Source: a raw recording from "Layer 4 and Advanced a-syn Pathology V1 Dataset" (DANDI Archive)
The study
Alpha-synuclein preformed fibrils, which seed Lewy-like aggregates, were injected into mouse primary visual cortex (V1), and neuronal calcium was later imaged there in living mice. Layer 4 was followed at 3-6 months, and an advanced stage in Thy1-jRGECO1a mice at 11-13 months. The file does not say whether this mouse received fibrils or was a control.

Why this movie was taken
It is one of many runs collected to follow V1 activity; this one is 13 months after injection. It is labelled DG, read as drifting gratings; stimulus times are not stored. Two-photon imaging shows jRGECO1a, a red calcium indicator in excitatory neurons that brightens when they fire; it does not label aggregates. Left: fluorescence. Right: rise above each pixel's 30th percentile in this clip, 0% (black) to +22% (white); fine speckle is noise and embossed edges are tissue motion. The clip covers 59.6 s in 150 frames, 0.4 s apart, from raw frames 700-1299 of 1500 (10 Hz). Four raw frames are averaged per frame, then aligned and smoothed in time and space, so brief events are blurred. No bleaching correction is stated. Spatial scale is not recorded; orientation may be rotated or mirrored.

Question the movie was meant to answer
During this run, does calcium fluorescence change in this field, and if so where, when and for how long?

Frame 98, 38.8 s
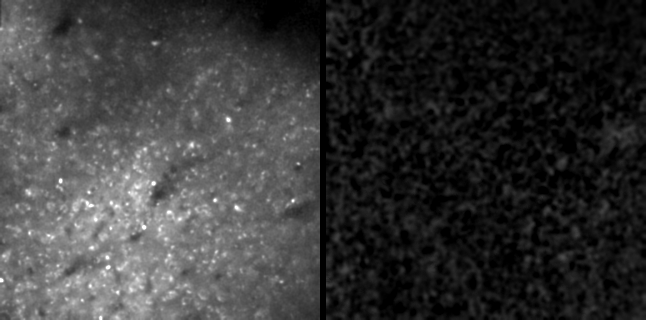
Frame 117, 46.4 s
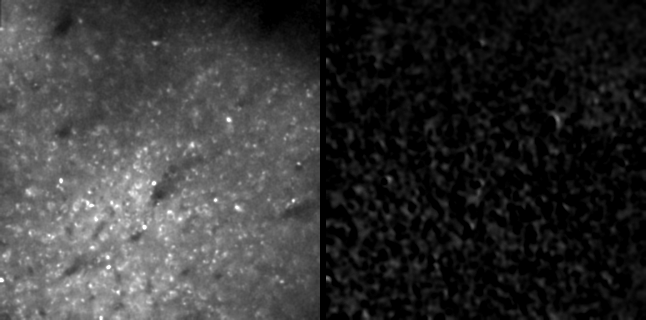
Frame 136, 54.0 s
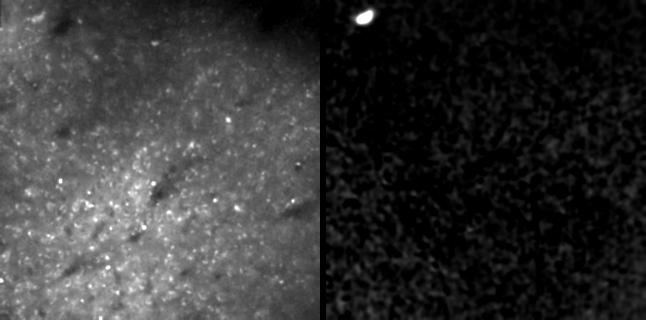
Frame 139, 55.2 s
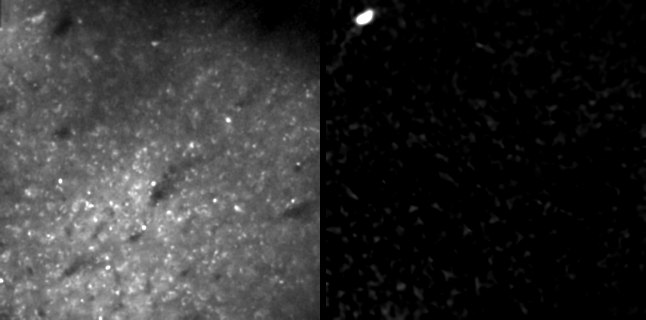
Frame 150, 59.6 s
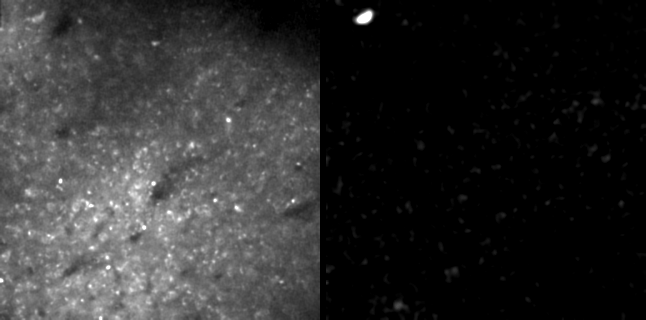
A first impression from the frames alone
Silent element ramps up over about 2 s and holds a very high plateau to the end. Seen in frames: the element is at baseline until 49.6 s, rises from 50.0 s to about 80% by 52 s and is still about 66% raised at 59.6 s. The whole outline brightens and stays nearly constant, and no other element in the field behaves this way. Established: in Thy1-jRGECO1a mice the soma signal halves in about 110-180 ms, so calcium must be kept high or cleared unusually slowly. Inference: sustained firing, a local calcium overload in a stressed cell or swollen process, or a bright perivascular structure moving into the focal plane. The slow ramp and vessel-side position keep the last option open, although the outline does not appear to travel.

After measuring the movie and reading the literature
Silent brain cell switches on and stays bright
In one of six one-minute clips from aged mice of a Parkinson's-type study, a dark, cell-sized structure in the visual cortex brightened in about 1.5 seconds and stayed bright for at least 8 seconds until the clip ended; one other clip, from a second mouse, shows a neuron with dendrites doing much the same for about 45 seconds, so a rare long calcium signal in single neurons is likely, but its cause, and any role of the fibrils, is untested.

What cannot be tested comes first: there is no second colour, depth stack, histology, treatment code or raw 10 Hz frame here, and the clip ends before the event does. An unbiased search for dendrites of the main element was mixed. Its identity as a neuron is therefore inferred.

The observation itself is correct. One element, dark for 50 s, rises in 1.5 s and keeps 86% of its rise at the end, 8 s later. Averaging and smoothing lengthen the ramp and hide any spike steps, but cannot make the plateau. The outline is fixed, one pattern explains 98% of the change, and no pixel is clipped. The field does shift by about 0.6 px, and its texture changes a little, at the same moment. However, the element is off in all 11 earlier frames at the same position, and in every earlier frame whose surroundings resemble the early plateau as closely as plateau frames resemble each other. This makes a shift of the tissue unlikely. It does not exclude a bright perivascular cell moving by itself along the depth axis.

One of five other movies, from mouse 1222, has a matching event. A dim, round neuron with three dendrites switches on in about 1 s and declines to about a fifth by 59.6 s. One side of the soma leads by about 0.3-0.5 s and falls last; the dendrites lose most of their signal at 44-48 s, before the soma. The soma is partly clipped by the display, which flattens its top, but an unclipped site also stays above half until 51.6 s. The detector also flagged one element in each of two other movies; these are fluctuating bursts, not steps. Ordinary transients there last mostly 1-2.5 s, and the published half-decay for the line is 0.11-0.18 s.

I infer a long calcium plateau in a single neuron, about 70%. A swollen process, or a moving perivascular cell, remains possible. The first reader's 'sustained firing' and 'calcium overload' are both untested mechanisms, as are light damage and indicator toxicity. The nearest paper opened, PMC9699699, reports ultralong calcium signals in cultured neurons after long GCaMP expression. What is left as new is the step onset and near-complete time course in living aged cortex, from one clear neuron and one probable one. No paper from this dataset was found. Two events in six clips is a count, not a rate, and says nothing about alpha-synuclein. Next: raw files to their ends, treatment codes, and the same cells in later sessions.

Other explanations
(1) Bright perivascular or immune cell moving into the plane: about 10%. For: ramp, elongated shape, near a vessel, no resting soma, coincident field shift. Against: fixed centroid and outline; parts rise together within about one frame. A cell entering along the depth axis need not slide sideways and would also escape the texture-matching test, so it is not excluded.
(2) Axial tissue shift revealing an existing bright soma: about 4%. For: texture change at onset. Against: many texture-matched frames with the element off; neighbouring spot rises 0.5 units.
(3) Swollen process or dendritic segment with local calcium rise rather than a soma: about 15%. For: elongated; left bead rises 12 units with it. Against: that rise is within the range of light spread, about 5-15 units at 3-5 px.
(4) Display, clipping, splicing or bleaching artefact: about 1%; element unclipped, rest of field continuous.
(5) Light damage or long-term indicator effects: possible causes of a real plateau, not alternatives to it; not testable here.

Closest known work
Nearest: PMC9699699 (opened). Cultured cortical neurons with long GCaMP6m expression occasionally show 'ultralong lasting' calcium signals that the authors say may be associated with apoptotic death. Same: rare long single-neuron signals after long indicator expression. Different: culture, green viral indicator. Left as new: a step onset, and in 1 cell a near-complete onset-to-offset course, in living aged Thy1-jRGECO1a visual cortex.
PMC8643497 (opened): nine months after striatal fibril seeding, cortical neurons have larger transients with unchanged kinetics; passages read mention no tens-of-seconds plateau. Its kinetics used isolated single transients only.
PMC6181368 (opened): the mouse line; half-decay 110-180 ms; no plateaus in passages read.
PMC13247236 (opened): spontaneous 'plateau-like' somatic events in CA1, mimicked with 1 s stimulation; a physiological setting, duration not found in passages read.
PMC11232372 (opened): calcium-overloaded 'filled' neurons in injured neonatal slices, not taking part in network activity.
PMC7328672 (opened): APP/PS1 neurons with high mitochondrial calcium die within 24 h.
PMC12077891 (opened): persistent calcium rise after NMDA in cultured mutant-prion neurons.
PMC4916329 (abstract only): excess depolarisation and microglial contact in slices.

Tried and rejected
Dendrite of the main element: a hand-picked line gave a step of 3.1 units (null 0.03 +/- 0.69, maximum 2.8, n 384) and 2.4 after motion regression, but the line was drawn on the same data. An unbiased radial search was negative for frames 127-138 (2.73; 59% of 255 null sites equal or higher) and positive for 139-150 (3.54; 0 of 255), while it found the dendrites in 611. Not claimed.
My first draft said the 611 dendrites fade long before the soma: flank-subtracted traces show they last to about 40 s; corrected. The left dendrite is noisy (peak 6.9 against sd 2.9), and slow field changes in that movie lower all sites by about 10 units by the end.
My first draft said the detector found nothing in 487 and 686: it flagged one bursting element in each; corrected.
Spread to neighbouring beads: not separable from light spread. Site matching in other runs of mouse 1161: failed. The plateau dip near 55.2 s (about 7 of 68 units) follows a small field-wide change and was not interpreted.

